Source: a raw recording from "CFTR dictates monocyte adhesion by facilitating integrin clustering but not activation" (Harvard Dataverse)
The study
The authors ask how CFTR, the protein mutated in cystic fibrosis, affects the way monocytes adhere, a process that depends on integrins. The flow recordings span three experiment days, with or without the chemokine CCL2 and with 0, 10 or 50 µM CFTR inhibitor.

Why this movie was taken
It is one of many short fields recorded to compare these conditions. Here there is 10 µM CFTR inhibitor (compound and timing not recorded) and no CCL2 (inferred from the folder label). The paper describes a chamber coated with P-selectin and ICAM-1. Flow runs right to left (inferred from motion); shear stress and time since flow began are unknown. 'Adherence' names the assay, not what each cell does. Grey is transmitted light with DIC-like relief; integrins are not labelled. The dark band at the top appears to be the channel wall. Single panel, about 0.97 µm per pixel (inferred), 30 raw frames 0.1 s apart (rate inferred), 0 to 2.9 s, fixed contrast, no registration. Cell density differs between fields, so one field cannot show an inhibitor effect.

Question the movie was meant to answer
How do monocytes behave on the coated surface under flow with the CFTR inhibitor and without CCL2?

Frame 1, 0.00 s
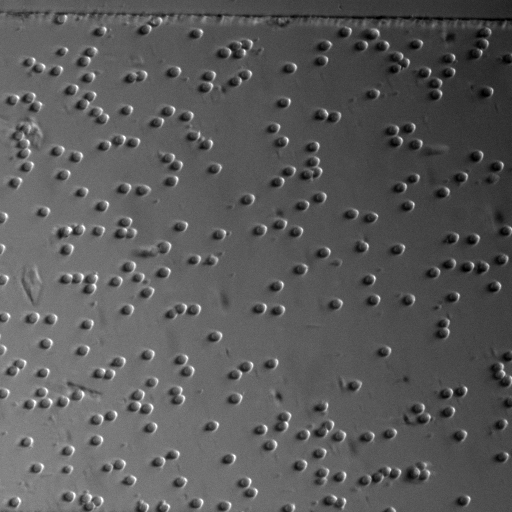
Monocytes in this chamber are caught between the drag of flowing medium and bonds to two coated proteins, P-selectin and ICAM-1. In other work, PSGL-1 on monocyte microvilli binds P-selectin through bonds that form and break quickly, so a cell is captured and rolls. β2 integrins, chiefly LFA-1, then bind ICAM-1. Bent, low-affinity LFA-1 holds weakly. CCL2 signalling through CCR2 normally drives talin and kindlin to extend and activate it, turning rolling into arrest. Without CCL2 that push is missing, although PSGL-1 engagement can itself partly prime LFA-1. CFTR is an anion channel, and the study asks whether its activity influences this integrin step. Here it is exposed to inhibitor.

At this moment the surface already carries many monocytes, probably captured earlier. Nearly all are sharply focused in one plane, which fits cells at the coated floor. They are compact and round, with no obvious spreading or polarised front, so they have not progressed to crawling. Many sit singly, others in pairs, short strings and clusters, perhaps because bound cells help capture neighbours or because clumps arrived together. Shape cannot separate rolling, firm arrest or mere settling; displacement over the next seconds must do that.

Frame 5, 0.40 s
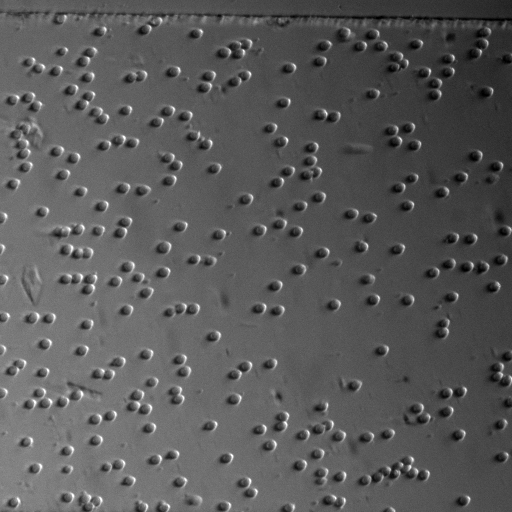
The bound monocytes creep slowly or hold, while fast exchange with the stream continues. Most single cells move only about 0.2 to 1.5 µm downstream in 0.4 s, at most a few µm/s, while fixed debris stays put, so this is not drift. That pace fits slow rolling on P-selectin, perhaps braked further by partly primed LFA-1. Some do not measurably move, but 0.4 s cannot separate arrest from very slow rolling.

Cells drifting just above the surface pass as streaks near 200 µm/s, about a hundred times faster than the creepers, which shows how strongly bonds brake them. One such streak proves to be a pair: it stops within about 0.1 s beside a bound monocyte and comes into focus as two round cells. This suggests the bound cell helped catch the pair, though direct capture on the coating is possible. Just upstream, one member of a trio lets go and is swept past its neighbours at roughly 300 µm/s, so its bonds were reversible under this flow. In the large cluster, stacked cells tumble over one another before settling by 0.40 s.

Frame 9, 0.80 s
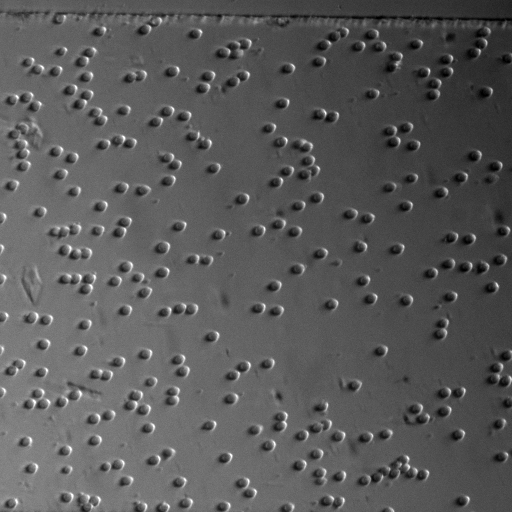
Passing monocytes are now being recruited beside cells already on the surface. Near mid-field, one drifting at roughly 200 µm/s reaches the upstream side of a bound cell, overlaps its image, slows, and by 0.80 s a cell sits just downstream. Most likely the newcomer rode over the bound cell and came to rest ahead of it. The bound cell moves about 5 µm, against about 1 µm for most neighbours, so some of its bonds probably gave way under the collision or added drag before it was held again. Near the channel wall, two overlapping cells likewise separate into a short string. In other leukocytes, L-selectin binding PSGL-1 on a neighbour mediates such secondary capture; slow flow behind a bound cell could also help.

Rolling is uneven. One cell barely moves for 0.3 s, then skips about 7 µm in 0.1 s, as expected if a few selectin bonds break and new ones form downstream. Other cells still do not measurably move, and may be LFA-1-held. None has visibly spread.

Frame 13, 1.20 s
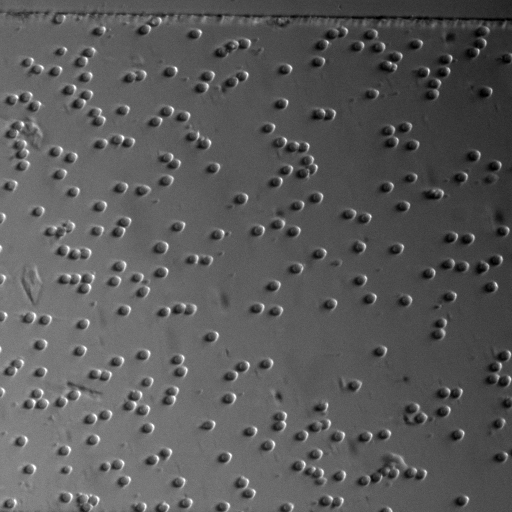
Collisions and neighbour contacts now shape much of the adhesion. A monocyte, probably one perched on the large cluster, leaves near 0.8 s at about 300 µm/s and by 1.10 s sits sharp beside a small group about 75 µm downstream, so release is followed by capture within 0.3 s. At 1.20 s several of the cluster's outermost cells lose their places within about 0.1 s, leaving a blurred mass slightly downstream while the lower row barely moves. They were probably perched partly on neighbours, with few bonds to the coating; no striking cell is clearly seen, so drag alone may have been enough.

Elsewhere, a fast cell runs into a single rolling monocyte, and the two overlap at 1.20 s, their outcome undecided. A previously overlapping pair in the mid-field chain has resolved into two sharp, adjacent cells, so such contacts can end in retention.

Most single cells still creep 0.4–2 µm in 0.4 s, and a few advance about 3–6 µm, consistent with selectin-type rolling. Several show no measurable displacement, limiting them to below about 1 µm/s. LFA-1 may hold these even without CCL2, but the inhibitor's effect cannot be read from this field.

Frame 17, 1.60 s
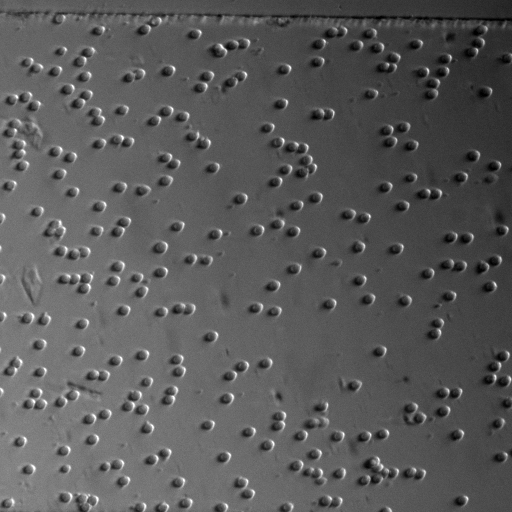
Adhesion proves locally reversible: cells that lose one hold can regain another nearby. The outer cells knocked loose from the large cluster travel about 25 µm over 0.3 s, well below stream speed, then come back into focus stacked at the cluster's downstream end. They probably tumbled over neighbours, using brief cell–cell or selectin bonds, before being held again. In a small group downstream, one cell similarly passes to its neighbours' other side and stays. Both transfers are rearrangements, not net recruitment.

The collision left undecided at 1.20 s ends in capture, at least for now: two sharp cells sit side by side. The original roller has probably shifted only a few µm, so the newcomer most likely rode over it and came to rest on the downstream side. By contrast, a pair that was sharp blurs by 1.60 s, so it may be losing its hold or being overrun.

Elsewhere a touching pair advances about 3–4 µm together, as in coordinated rolling, while several single cells remain fixed. LFA-1 could hold these, but their round shape gives no sign of later spreading.

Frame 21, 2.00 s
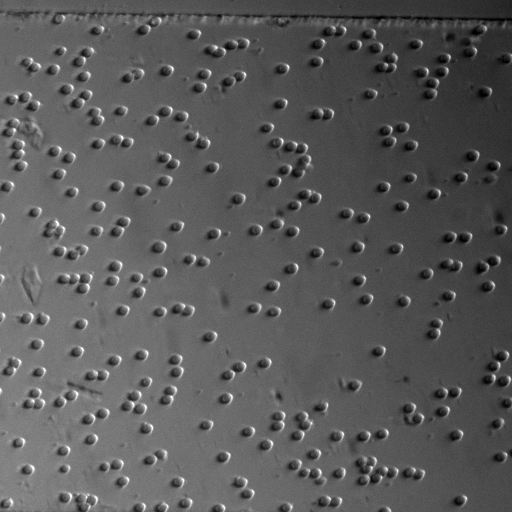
Capture and release now look like two sides of the same weak bond. The pair made by the 1.20 s collision splits: its downstream member, most likely the newcomer, lifts at 1.70 s and is gone by 1.80 s, leaving its partner almost still. That hold lasted only about 0.5 s, which fits a few short-lived selectin bonds better than integrin arrest. A long streak continues on the same path, and by 1.90 s a cell has landed beside a single bound monocyte about 110 µm downstream. It is very probably the released cell caught again, having travelled at roughly 550 µm/s, faster than the 200 µm/s drifters of the first second, so it may have swung higher into quicker fluid.

The blurred pair of 1.60 s did not escape: its rear cell passed its partner, and both refocused beside a third. Stacked cells in the large cluster and near the channel wall have likewise spread into side-by-side positions, probably gaining contact with the coating. At 2.00 s the middle cell of an upstream chain slips and blurs, its fate open.

Other single cells keep creeping or holding, still round.

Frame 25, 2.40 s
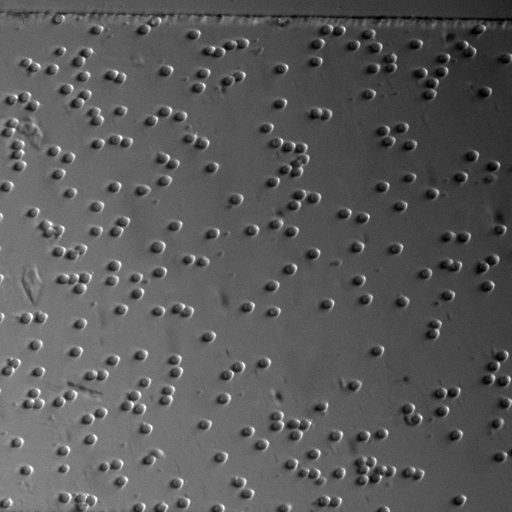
Neighbouring bonds now give way without costing the monocytes their place on the surface. Near the channel wall, a touching pair blurs at 2.10 s, lifting or tumbling, with no striking cell visible. By 2.20 s two sharp cells sit on average about 15 µm downstream with their tilt reversed, then creep only a few µm. This fits the rear cell swinging over the front one: their cell–cell contact probably outlasted their bonds to the coating, and new bonds, probably PSGL-1–P-selectin, braked them.

The slipping chain cell left open at 2.00 s is also held again, sharp beside its downstream neighbour. Single members of several small groups shift roughly 5–8 µm past or away from partners that barely move, so adhesion is set cell by cell. One member of another pair is smeared at 2.40 s and may be letting go.

A faint, thin streak, probably a cell or particle higher in the channel, crosses most of the field at about 1800 µm/s without being caught: only cells near the floor can meet the coating. Single cells cover from almost nothing to about 4 µm, still round, so rolling and possible LFA-1 holding continue side by side.

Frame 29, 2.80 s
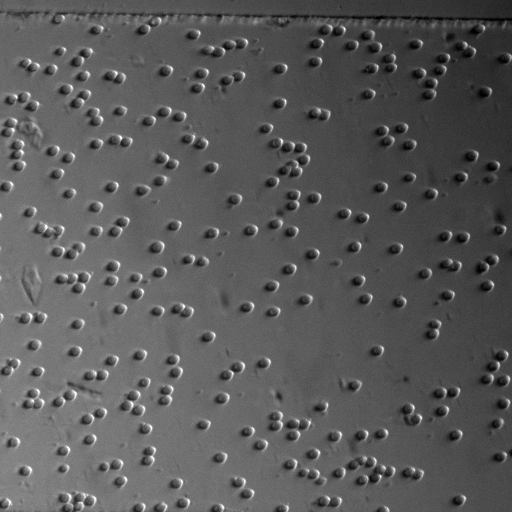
A single rolling monocyte now shows that the coating alone can hold a slipping cell again. In the open area below mid-field, it creeps about 3 µm by 2.60 s, then slips about 18 µm. It is smeared along most of the path at 2.70 s and sharp again by 2.80 s with no neighbour beside it, so the jump took between 0.1 and 0.2 s. That pace is somewhat below the near-floor drifters' 200 µm/s, so it probably stayed close to the surface. Perhaps its few P-selectin bonds broke together and PSGL-1 rebound downstream; in rolling neutrophils a single snapped membrane tether also makes the cell jump forward (PMC4928115).

The pair member smeared at 2.40 s did not escape; by 2.50 s it sits sharp alongside its partner. In the dense lower cluster, a cell shifts to the downstream edge by 2.60 s and stays.

Most other cells creep about 2 µm or less, or hold, still round. Without CCL2 and with inhibitor, these monocytes bind, slip and rebind, while some stay put. Under 3 s cannot establish LFA-1 arrest, and one field cannot assign any of this to CFTR.

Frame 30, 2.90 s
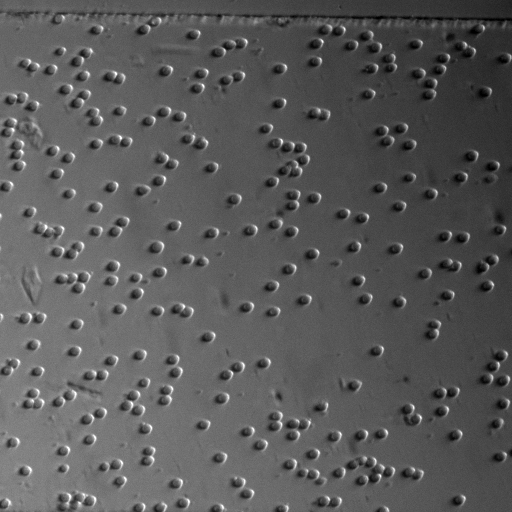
Release ends the recording as plainly as capture did. Near the channel wall, the downstream end cell of a four-cell chain leaves its place, and a streak appears on the same path just downstream, its far end roughly 55 µm away. This is most likely the released monocyte, already at about 300 µm/s or more rather than a creeping pace, so its bonds to both the coating and its neighbour probably failed almost together. It was probably one of two cells stacked there at 1.60 s, so it may never have built many bonds to the coating. Its three partners do not measurably move. The recording stops before showing whether it binds again.

The monocyte that slipped alone by 2.80 s moves only another 1–2 µm, with no neighbour to help, which supports rebinding to the coating itself. Most others move less than 0.5 µm, still round.

Over these 3 s, without CCL2 and with inhibitor, monocytes are retained by reversible, probably selectin-led bonds. LFA-1 may hold the stationary ones, but arrest and any CFTR effect remain untested by this field alone.

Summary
Monocytes here are held against flow by bonds to coated P-selectin and ICAM-1. In other work, PSGL-1 on P-selectin gives rolling, and activated LFA-1 on ICAM-1 gives arrest. The floor is already populated at 0.00 s. From 0.00 to 2.90 s most cells creep downstream at 1.5–3 µm/s (median about 2.3 µm/s), while unbound cells pass at about 200 µm/s near the floor, and a streak probably higher up at 1800 µm/s. About 15 of some 220 cells followed throughout move less than 2 µm in all.

Around these steady cells, bonds keep failing and re-forming. A pair is caught beside a bound monocyte by 0.40 s, and another passing cell by 0.80 s. Cells lost from a cluster at 1.20 s are held again by 1.60 s. A newcomer caught in a collision at 1.20 s lets go between 1.70 and 1.80 s and is very probably recaught about 110 µm downstream by 1.90 s. A lone monocyte slips about 18 µm and re-sticks by 2.80 s. At 2.90 s a chain's end cell releases, its fate unseen. No cell visibly spreads or crawls.

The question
The movie answers this partly. With inhibitor and without CCL2, these monocytes remain able to bind under flow: most roll slowly, some hold still, and a few slip, release or rebind. Comparing 0.00 with 2.90 s shows creeping and holding; 0.40, 0.80 and 1.60 s show capture; 1.80 and 2.90 s show release; 2.70–2.80 s shows lone rebinding. In one same-day field with CCL2 and no inhibitor, about 99% of tracked objects moved less than 2 µm in 2.9 s, against about 9% here, some of them debris. Rolling without chemokine-driven arrest fits that contrast. Two fields with neither CCL2 nor inhibitor also creep, at a median near 2.7 µm/s; three inhibitor fields, this one included, give about 1.6–2.3 µm/s. Cell density differs, so this is not evidence of an inhibitor effect. The stationary cells may be held by LFA-1, but integrins are unlabelled and 2.9 s is too short to establish firm arrest. Testing the inhibitor needs replicate fields at 0, 10 and 50 µM, with and without CCL2, at known shear.

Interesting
1. Several captures end beside bound cells (0.40, 0.80, 1.10, 1.60, 1.90 s), and one lasts only about 0.5 s before the cell is very probably carried on to another neighbour. I am moderately sure of the pattern but unsure of its cause, because crowding makes chance contact likely. Compare landing sites with random placement, lower the density, and block L-selectin or PSGL-1.

2. A lone monocyte slips about 18 µm in 0.1–0.2 s, then holds (2.60–2.90 s). Few load-bearing bonds, patchy P-selectin or a snapped membrane tether could explain it; in neutrophils, tether breakage causes forward jumps (PMC4928115). The slip is clear; the mechanism is a guess. Use faster imaging with a membrane dye, and map the coating.

3. A few cells that barely move throughout look slightly irregular or carry small attached material, unlike most rollers. They could be locally activated, damaged or stuck non-specifically. On P-selectin, neutrophil β2 integrins can activate locally within a second (PMC9692129), so holding without CCL2 is plausible. Confidence is low, since some round cells also hold. Combine a viability dye, an antibody to extended β2 integrin and LFA-1 blockade, and record for minutes.

